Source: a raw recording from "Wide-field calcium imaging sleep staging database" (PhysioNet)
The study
A collection of GCaMP recordings from 12 mice at 16.81 Hz, cut into 10 s epochs that the authors scored as wake, NREM sleep, REM sleep or artefact. Further genotype details are not given.

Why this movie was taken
It is one of many recordings in the collection. This minute of mouse Ms2 was picked to hold a change of state if there was one, not for what it shows, so it may be uneventful. The authors' scores are NREM for the three epochs from 0 to 30 s and REM for the three from 30 to 60 s. A single panel shows the whole dorsal cortex, front apparently up; single cells are not resolved. Grey level reports the processed GCaMP signal: mid-grey is baseline, white +1.2%, black -1.2%, black also outside the brain. Contrast is fixed for this movie only. The whole-brain mean appears to have been removed, so shared slow waves are hidden and regions can look opposed. There are 504 frames over 60 s, each the mean of 2, enlarged 4-fold. Scale not recorded; no stimulus is mentioned.

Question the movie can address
Does the spatial pattern or timing of cortical calcium signal differ between the scored states, and if so where and when?

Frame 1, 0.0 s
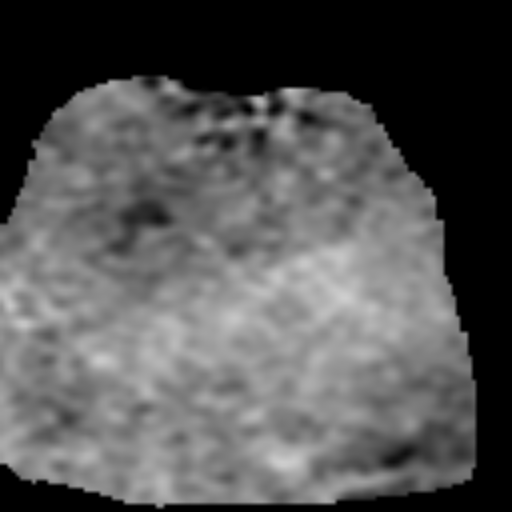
The dorsal cortex of a sleeping mouse is being filmed, with frontal and motor areas toward the nose, somatosensory and parietal areas behind them, and visual and retrosplenial areas at the back. GCaMP brightens when calcium enters active cells, probably mostly excitatory neurons, so each point pools the spiking and synaptic activity of many cell bodies and processes. In NREM sleep, thalamocortical networks are known to alternate between depolarised up states and silent down states, producing slow waves that often travel across cortex. In REM sleep, cholinergic drive rises while noradrenergic and serotonergic neurons fall silent, and cortex leaves this alternation for more desynchronised, region-specific activity. The movie can test whether regional patterns change near the scored NREM-to-REM switch at 30 s.

Now, in scored NREM, the cortex shows a modest regional imbalance: central to parietal cortex lies above baseline, most clearly in one hemisphere, while frontal cortex is lower, with a compact low patch in the opposite frontal-motor area. This could be one phase of a slow wave, but a single frame cannot show travel, and with the global mean removed, "low" means only less than the rest. The fine speckle at the frontal midline and the dark posterior edge streak are more likely vessel, motion or noise effects than neuronal activity.

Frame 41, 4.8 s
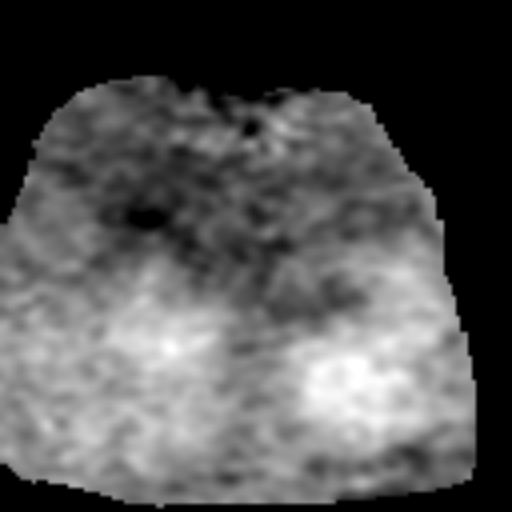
Still in scored NREM, the cortex moves from a weak imbalance to a strong front-to-back split, in repeated pulses rather than one rise. Near 1 s the regions differ little. Paired parietal patches flank the midline from 1.8 to 2.4 s while frontal cortex falls, ease near 2.5 s, then return near 3.0-3.3 and 4.1 s. In the hemisphere that was brighter at the start, central cortex is high from 3.8 to 4.3 s and back at baseline by 4.4 s. The visual-parietal area behind it rises only then, peaking near +1.0% at 4.8 s as frontal-motor cortex reaches its lowest.

Homologous areas probably rise together through callosal and shared thalamic input, with posterior networks in a more depolarised phase than frontal ones. No moving edge links the central patch to the later posterior one, so two successive local up states fit better than one wave, although a hand-over within 0.2-0.3 s could still be a fast wave. Mean removal also exaggerates the frontal fall. The compact frontal-motor low patch fades and returns at the same spot, so a vessel or local optical effect now seems as likely as neuronal silence.

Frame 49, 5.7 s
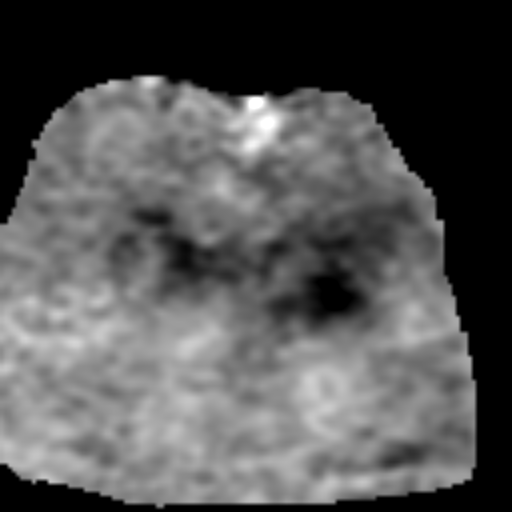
The posterior activation ends unevenly in the two hemispheres. In the hemisphere that was brighter at the start, the visual-parietal focus falls from its peak to near baseline between 4.8 and 5.2 s. The opposite parietal patch peaks later, near 5.0 s, and is still about half as high at 5.6 s. Lateral frontal cortex recovers by 5.2 s. The patches dim in place with no clear moving edge, which fits local up states that end separately better than a wave sweeping across them. With the mean removed, though, frontal cortex catching up would look similar. Calcium clearance and GCaMP unbinding also smooth the decline, so spiking may have stopped sooner.

Meanwhile a low band forms across medial motor and central cortex on both sides. The central area that was high near 4 s is already low by 5.2 s (about -0.6%), then deepens abruptly to -1.0% at 5.7 s. Those neurons are probably entering a down state before the opposite parietal cortex has finished its up state. The compact low spot in the opposite frontal-motor cortex weakens and returns without moving, still suggesting a vessel or local optical effect. These shifts all occur within scored NREM.

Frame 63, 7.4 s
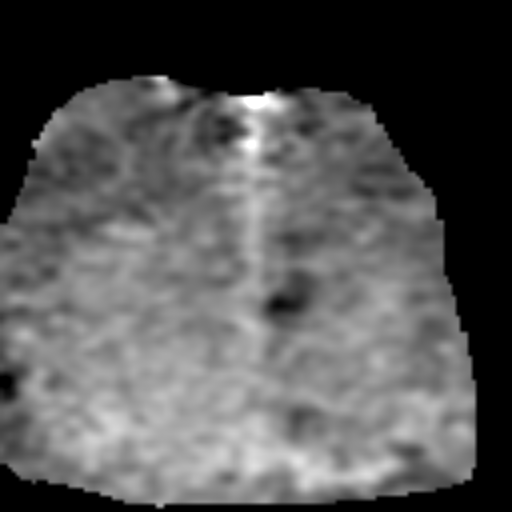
The low central band lasts long enough to be a real event. Motor-central cortex on both sides stays low from 5.7 s, deepest near 6.3 s, is about half recovered by 6.9 s and near baseline by 7.5 s. Counted from its start near 5.2 s, the low lasts roughly 2 s. Such a lasting silence, shared by matching areas, fits a local NREM down state coordinated through callosal or thalamic links, although the imbalance between hemispheres suggests unequal depth. Slow calcium clearance may stretch its apparent length, so several short down states could be merged.

From 6.9 to 7.3 s low signal occupies more frontal cortex while posterior areas are relatively high; by 7.5 s the central areas have levelled, leaving a small low focus beside the midline. A line along the midline, probably the sagittal sinus, brightens as the posterior edge streak turns from low to high. The line comes after the sensorimotor fall rather than with it, so a drop in blood volume following reduced activity fits well; a cortex-wide fall hidden by mean removal, or slight brain movement, could also do it. All this remains within scored NREM.

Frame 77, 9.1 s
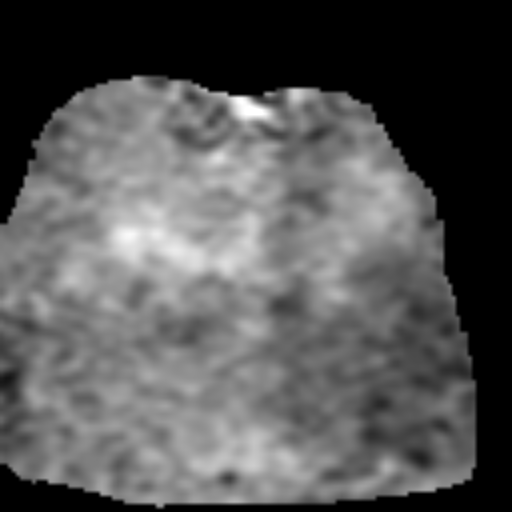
The cortex passes through a quiet, nearly uniform phase before regional differences return. Frontal cortex catches up with the rest by about 8.0 s. Central, probably sensorimotor, areas dip at 8.8 s for a single sample and are back at baseline 0.1 s later. That is too brief for a calcium-reported down state, so breathing, pulse or noise is more likely. From 8.9 s the hemispheres diverge: in one, a motor-central band just ahead of the dip brightens to about +0.8%, while lateral and posterior cortex falls in the hemisphere containing the small low focus. Synaptic drive has probably triggered a local up state in that band, since the rise holds over consecutive samples, but mean removal may deepen the opposite fall.

The midline line stays bright through 8.8 s and is largely lost at 9.1 s. Its loss as motor activity returns fits renewed blood volume, or recovery from a hidden cortex-wide fall. The small focus beside the midline persists throughout, which a vessel, an optical effect or local silence could explain. All this occurs within scored NREM.

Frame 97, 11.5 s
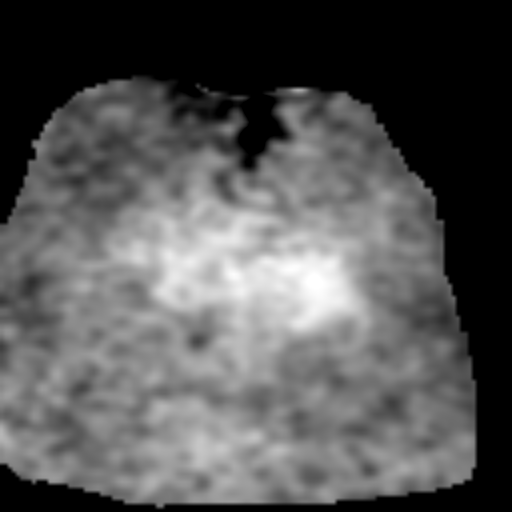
Central and motor cortex enters a series of strong activations shared by both hemispheres. The one-sided event of 9.1 s does not simply fade: at 9.5-9.7 s the opposite motor-central cortex joins it, giving a paired activation that reaches about +0.9% and +0.8% and is nearly gone by 9.9 s. Paired motor-somatosensory patches rise modestly at 10.3 s, sink at 10.6 s, return at 10.9-11.1 s and are strong again at 11.5 s, now most in the hemisphere that had been low, while frontal cortex falls. This waxing and waning fits successive NREM up states in callosally linked sensorimotor areas, probably driven by recurrent and thalamic excitation. The two sides rise together with unequal strength, so no travel between them is seen, and mean removal may exaggerate the frontal fall.

The small low focus beside the midline disappears by 9.9 s and its site becomes strongly active, which argues against a fixed vessel or optical effect there. By contrast, the very low, sharp-edged patch growing at the frontal midline from 9.4 s follows the motor activation and is probably venous blood volume or slight brain movement, not neuronal silence. Scored state remains NREM.

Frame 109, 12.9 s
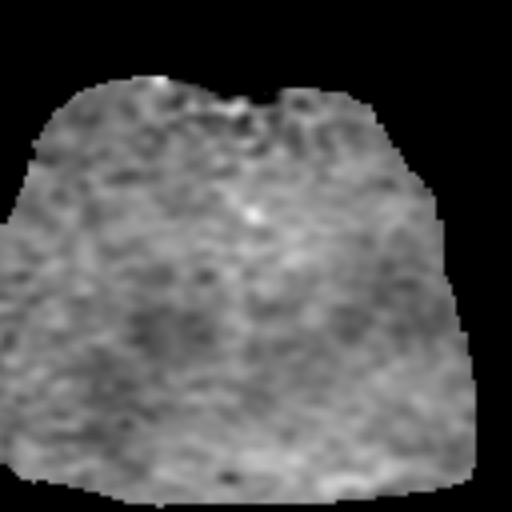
The sensorimotor up state flares once more before it ends. The paired central patches weaken just after 11.5 s, rebuild from 11.7 s and peak again at 12.0 s at least as strongly as before, near +1.1% in the more active hemisphere. They then fall to near baseline by 12.5 s, with a shrinking focus on the stronger side until about 12.4 s. Recurrent excitation probably fails as potassium currents and synaptic depression build up, while calcium clearance lengthens the fade. Just behind the less active patch, parietal cortex becomes modestly low from 12.6 to 12.9 s, perhaps a local down state, and lateral cortex opposite is also low.

The very low frontal-midline patch outlasts the cortical fade by about half a second and is nearly gone by 12.9 s. Weakly labelled tissue could look low when mean removal hides a cortex-wide rise, but the late return fits blood volume better, and movement remains possible given its sharp edges. The small bright midline spot stays fixed, so is probably a vessel effect. Scored state remains NREM.

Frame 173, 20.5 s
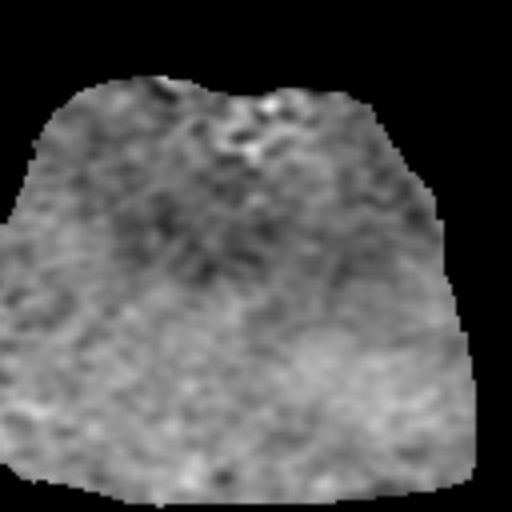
Posterior cortex in one hemisphere is activated repeatedly in pulses, while the anterior areas pass through highs and lows of their own. In the hemisphere that kept the last sensorimotor focus, a parietal-visual patch is up near 13.7 and 14.8 s, returns to baseline from about 15.5 to 16.2 s, rises again near 16.6 and 17.3 s, and is strongest at 19.0-19.5 s (about +0.65%), remaining broader but weaker at 20.5 s. Frontal cortex on both sides rises briefly at 15.1-15.5 s. That hemisphere's central cortex is active from 16.9 s and motor-central cortex on both sides joins at 17.7-17.9 s. Low signal lies in the opposite frontal-motor cortex near 16.7 s, then in medial motor cortex at 19.4 s and medial motor areas on both sides by 20.5 s.

This fits local NREM up and down states, with recurrent or thalamic input probably biasing one posterior network. Pulses separated by a return to baseline are hard to explain by slow blood-volume change alone. The opposite posterior cortex rises only slightly by 20.5 s. All this precedes the scored REM switch, so such contrasts cannot by themselves mark REM.

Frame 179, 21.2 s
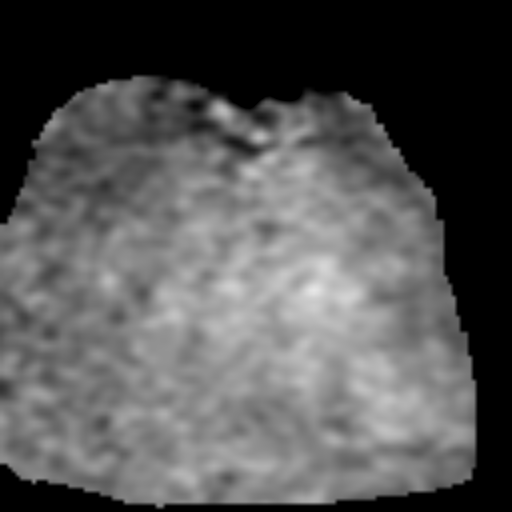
Central and medial motor cortex leaves its low phase, with both hemispheres changing together but unequally. The low band still covers sensorimotor cortex on both sides at 20.6 s and lifts on both sides at 20.7 s. In the favoured hemisphere central cortex then stays near baseline, while frontal-motor cortex opposite falls again until 21.1 s. At 21.2 s medial motor and central areas on both sides lie above baseline, highest in the favoured hemisphere, while low signal is left in frontal cortex on both sides. This central peak lasts only one or two samples.

This fits a weak local NREM down-to-up transition that both hemispheres enter together, as callosal or shared thalamic input would allow, with firmer recruitment on the favoured side. The favoured hemisphere's visual-parietal cortex is the steadier source of activity, high from 20.9 to beyond 21.2 s. The central rise adds to it rather than replacing it, so forward spread is not shown, and mean removal could shape the contrast.

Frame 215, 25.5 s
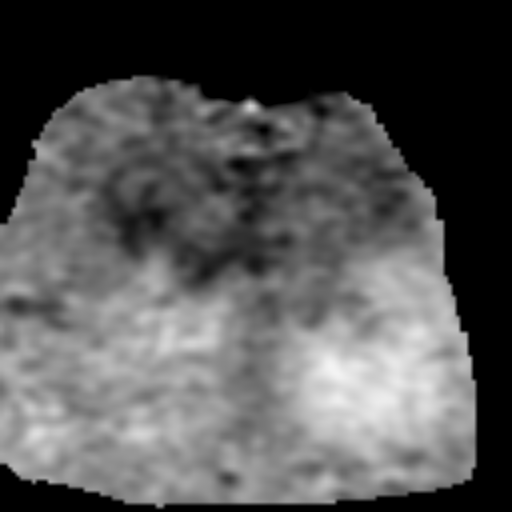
A strong sensorimotor up state ignites abruptly in both hemispheres, repeats once, and then activity passes backward into posterior cortex. Anterior areas are briefly higher near 22 s. Central cortex in the favoured hemisphere is mildly raised from 22.6 s, then both sides jump together at 23.2 s. The favoured focus reaches the display limit from 23.5 to 24.1 s, while its partner peaks at about +0.8%. Both dip near 24.3 s and rebuild to a second paired peak at 24.5-24.8 s. Joint onset with unequal strength fits shared thalamic or callosal drive acting on circuits of different excitability or labelling.

From 24.9 s motor cortex on both sides falls and the activity extends from central into parietal cortex, reaching the visual area of the favoured hemisphere by 25.5 s. The patches overlap as they shift over about 0.6 s, so a backward-travelling up state fits better here than two separate events, with motor networks entering a down state behind it.

The sharp low frontal-midline patch returns with this up state, as at 11.5 s, and stretches back along the midline by 24.8 s, supporting venous blood volume or a hidden cortex-wide rise over neuronal silence. Scored state remains NREM.

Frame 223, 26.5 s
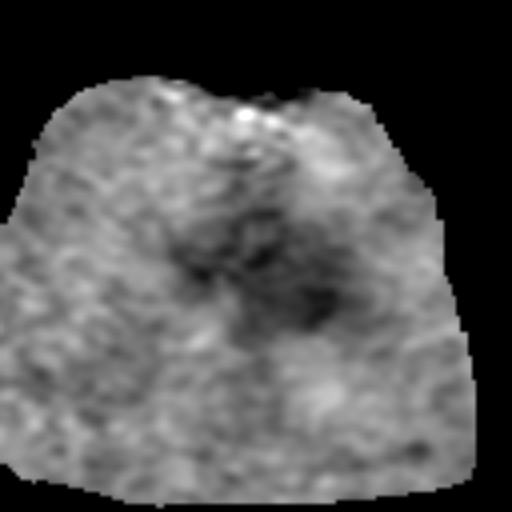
The strong front-to-back split ends as posterior cortex leaves its up state and the anterior down state contracts. The favoured hemisphere's parietal-visual activity holds near +1.0% until about 26.0 s, then fades in place by 26.4 s to a small remnant, much like the collapse of the same area near 5 s.

Low signal first lies mainly in motor cortex opposite and near the midline. By 26.0 s it also covers the favoured hemisphere's central cortex, although that sample's extra depth is brief. Frontal and lateral motor areas then recover, leaving medial central cortex low on both sides, mostly in the favoured hemisphere. This hemisphere had the stronger sensorimotor up state near 24 s, so stronger adaptation, such as potassium currents and synaptic depression, may prolong its silence. The shift could be a travelling down state or unequal local recovery.

The frontal midline brightens as contrast fades, well after motor activity fell, consistent with falling blood volume or a hidden cortex-wide fall, though movement remains possible. Scored state is still NREM.

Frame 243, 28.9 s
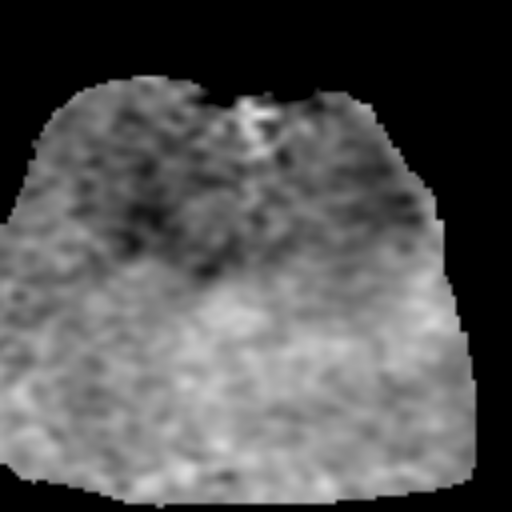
The central low recovers in steps and the low phase then moves to frontal and lateral motor cortex, while posterior cortex becomes broadly more active. Medial central cortex stays deeply low to about 27.0 s, when the favoured hemisphere's parietal-visual patch strengthens again to about +0.7%. The low weakens by 27.4 s but returns at nearly full depth at 27.8-28.1 s, so it is renewed rather than simply outlasting recovery. By 28.5 s frontal-motor cortex is low on both sides, and medial parietal, probably also retrosplenial, cortex is high. At 28.9 s that activity spreads over the posterior half of both hemispheres, more evenly than the favoured-side patch of 25.5 s.

Posterior networks are probably depolarising together through callosal or thalamic input, though mean removal exaggerates the frontal fall. In other mice, patterns with high retrosplenial and visual activity occur transiently in NREM and become more frequent over the 20 s before REM [PMC9653484], so this could be early transition. Similar splits occurred well within NREM here too, and the score remains NREM.

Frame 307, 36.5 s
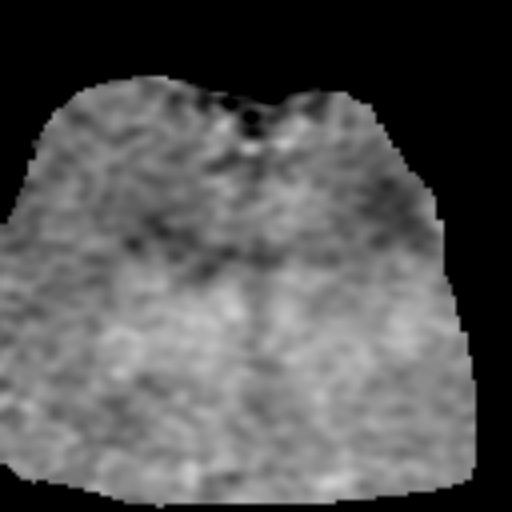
The cortex crosses the scored NREM-to-REM boundary without an abrupt switch: the front-to-back split of 28.5 s simply continues across it. Motor cortex is lowest near 29.2 s, mainly opposite the favoured side, and the contrast is strong at 30.0 s. Frontal areas recover for a moment at 30.2-30.3 s, leaving motor-central cortex low on both sides while paired parietal, probably medial visual, patches rise. The contrast peaks again at 31.3-31.7 s, inside scored REM, and is gone by 32.4 s. It resembles the earlier NREM splits, so slow-wave-like alternation may outlast the 30 s mark; 10 s scoring cannot place the true transition more finely.

Central cortex of the favoured hemisphere is mildly active near 33 s, and the field is nearly level at 34.0 s. From 34.6 to 35.5 s somatosensory-parietal cortex on both sides becomes active, farther forward than before, and is broader but weaker at 36.5 s. Rising cholinergic drive could be weakening local down states, but NREM had a similar lull near 8 s. The posterior bias therefore recurs rather than simply persisting.

Small low spots along the motor-central border of the less favoured hemisphere stay fixed throughout, so they probably mark vessels or another local optical feature.

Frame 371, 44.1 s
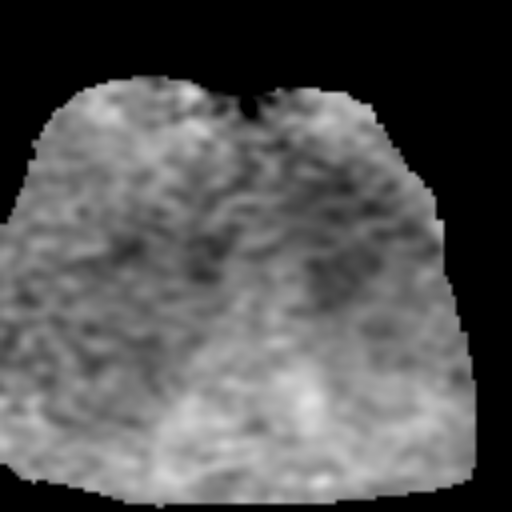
Posterior cortex settles into a more lasting, bilateral but modest activation, while motor-central networks keep falling relative to it. The somatosensory-parietal activity fades to near uniformity by 37.8 s. Frontal cortex on both sides rises briefly at 39.3-39.8 s. Visual, probably with retrosplenial, cortex lies above baseline from 39 s, strongest near 41.5 s, thinning to almost nothing at 43.3 s and returning medially by 44.1 s. No patch matches the intense sensorimotor peak near 24 s. In other mice, retrosplenial and visual cortex are more active in REM while motor cortex is suppressed [PMC9653484], which matches this pattern, but a posterior bias also recurred in NREM.

Motor-central cortex sinks on both sides to about -0.4 to -0.6% from 41.2 to 42.8 s, about equally in the two hemispheres. By 44.1 s the side with the fixed low spots has partly recovered, while motor-central cortex opposite stays lower. This could be a residual local down state, since slow oscillations are reported in REM too, or merely weaker drive. The spots still mark probable vessels. Arterioles dilate over tens of seconds in mouse REM [PMC7758068], so haemoglobin absorption may add to a slow dip.

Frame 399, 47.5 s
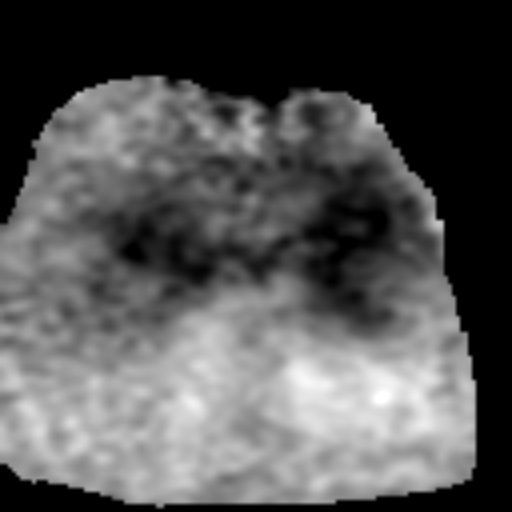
The posterior-active, motor-central-low pattern strengthens well into scored REM, but in pulses. It is clear in both hemispheres at 44.6-45.1 s, weakens by about half near 45.3 s, partly returns by 46.0 s, then grows to its strongest at 47.2-47.5 s, when motor-central lows reach about -1.0% and the visual-parietal peak +0.9%. The low band is deeper in the hemisphere with the fixed spots near 46.5 s, then at least as deep in the opposite one, while lateral frontal cortex stays nearer baseline. Parietal-visual cortex never fully loses its activity and is strongest opposite the spots.

Known REM cholinergic drive may sustain posterior firing while motor-central networks pass through local down states, since slow oscillations have been reported in cortex during REM. Alternatively, posterior surges could push steadier motor areas down through mean removal, although this would not explain why the low is confined to a band. Swings over half a second argue against blood volume alone, but one spot that outlasts the 45.3 s weakening still suggests a vessel. Compared with 44.1 s, the motor-central low is clearly deepening.

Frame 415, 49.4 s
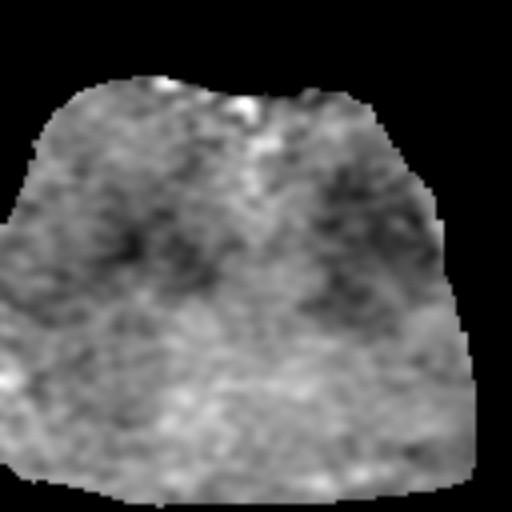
Motor-central networks hold at the bottom of this low phase and then begin to recover from the midline outward, within scored REM. The low is a nearly continuous band across both hemispheres from 47.5 to about 48.2 s. Its medial part lifts from about -0.7% to -0.2% by 48.9 s, leaving paired lateral lows that weaken in place only partly through 49.4 s. Medial motor neurons probably regain depolarising drive first, while lateral sensorimotor circuits lag. The lateral low has already lasted about 3 s since it deepened near 46.2 s, longer than the 2 s low near 6 s, so weaker drive or several merged local down states fit better than one simple down state.

Parietal-visual activity is greatest at 47.4 s, with the lows, but falls by half by 48.4 s while central cortex opposite the spots stays near -1.0%. That weakens the idea that a posterior surge alone pushed it down through mean removal. The posterior fade takes about 1.5 s, slower than the 0.4 s collapse of the favoured focus near 5 s, which suggests firing tapers off rather than stopping together. The remnant at the fixed spots still suggests vessels, and the brightening frontal midline a sinus or a hidden cortex-wide fall.

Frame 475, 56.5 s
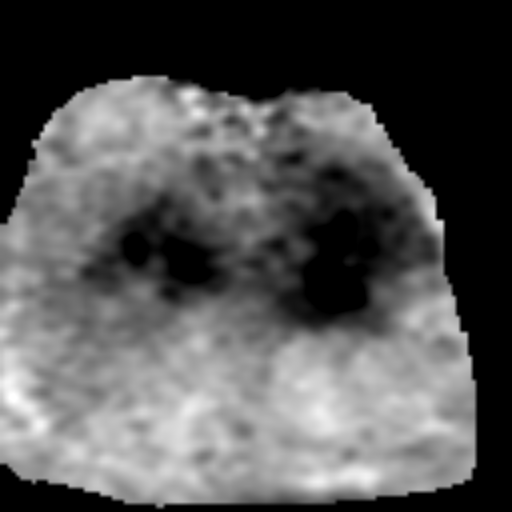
Motor-central networks recover only partly, then drop into a much deeper low phase as posterior cortex activates again, still within scored REM. The paired lows persist beyond 50.6 s, deepest in the hemisphere with the fixed spots at 51 s, and are weakest near 52.2 s, when frontal cortex is slightly high and the visual cortex of the favoured hemisphere has dropped below baseline. They return briefly at 52.7-52.9 s, then bilaterally from 54.0 s, and from 56.0 s reach the display limit opposite the spots, where they hold through 56.5 s. Parietal-visual and lateral frontal areas are then relatively high.

The return at similar sites suggests lasting weak drive rather than one low of 2-3 s, deepened by pulses that may be REM local down states, coordinated through callosal or thalamic links. Motor-central cortex stays low at 52-53 s even though favoured-side visual cortex is not active, so the low does not depend on a posterior surge there. REM blood-volume absorption could contribute, especially at the spots, and mean removal may exaggerate the contrast.

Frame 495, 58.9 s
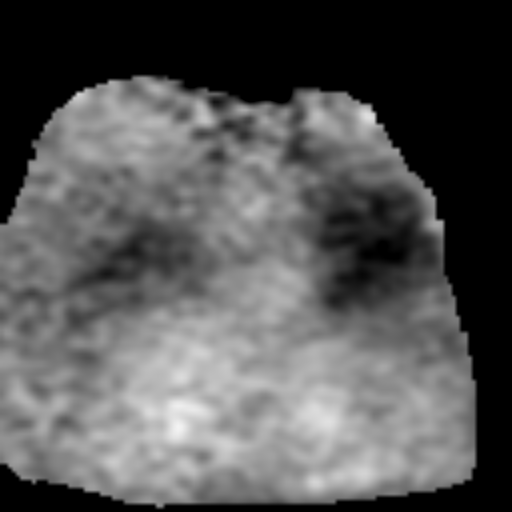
Motor-central networks stay deeply low without a real break from 56.5 to about 58 s, central cortex opposite the fixed spots remaining near the display limit. Cortex at the midline eases first, from about 57.0 s. Central cortex on both sides then recovers by almost half within about 0.5 s, between 57.9 and 58.4 s, and by 58.9 s the midline is at baseline. Deep lows remain laterally, most in the motor cortex opposite the spots, still near -0.9%. This repeats the medial-first recovery near 48.8 s, probably because medial circuits regain recurrent or thalamic drive earlier. The lateral lows do not deepen meanwhile, so the low is contracting rather than spreading outward.

Parietal-visual cortex stays active while the medial low lifts, so a posterior surge acting through mean removal cannot explain the change alone. The compact spots fade only gradually with the low around them, which leaves vessels or another fixed optical feature likely.

Scored REM thus shows a more lasting posterior-high, motor-central-low pattern than NREM, emerging gradually after 30 s; one transition cannot establish it as a REM signature.

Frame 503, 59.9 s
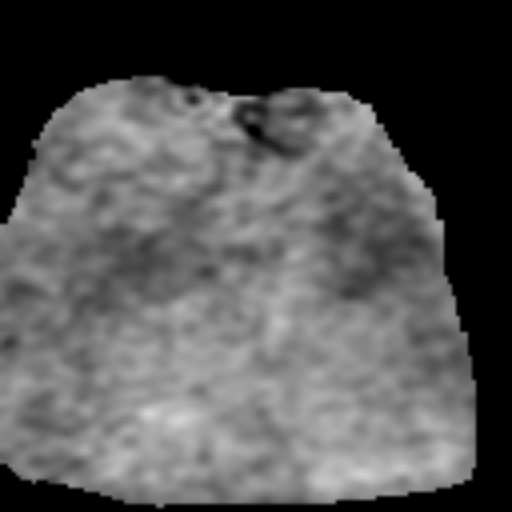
Lateral sensorimotor networks now follow the medial ones out of the low phase, while posterior cortex loses much of its activity, still in scored REM. In the hemisphere opposite the fixed spots, the low weakens in place; by 59.4 s its front part has partly recovered while its rear part stays deeper. Both hemispheres keep only modest lows from 59.5 to 59.9 s. This supports delayed return of recurrent or thalamic drive laterally over a low spreading outward.

The paired parietal-visual patches are strong at 59.0 s and fade to a remnant, mainly on the spot side. Both networks may be leaving one coordinated pulse, but because they level together, mean removal could link the two changes. The movie therefore ends with the REM pattern waning again: longer-lasting than in NREM, but pulsed rather than steady.

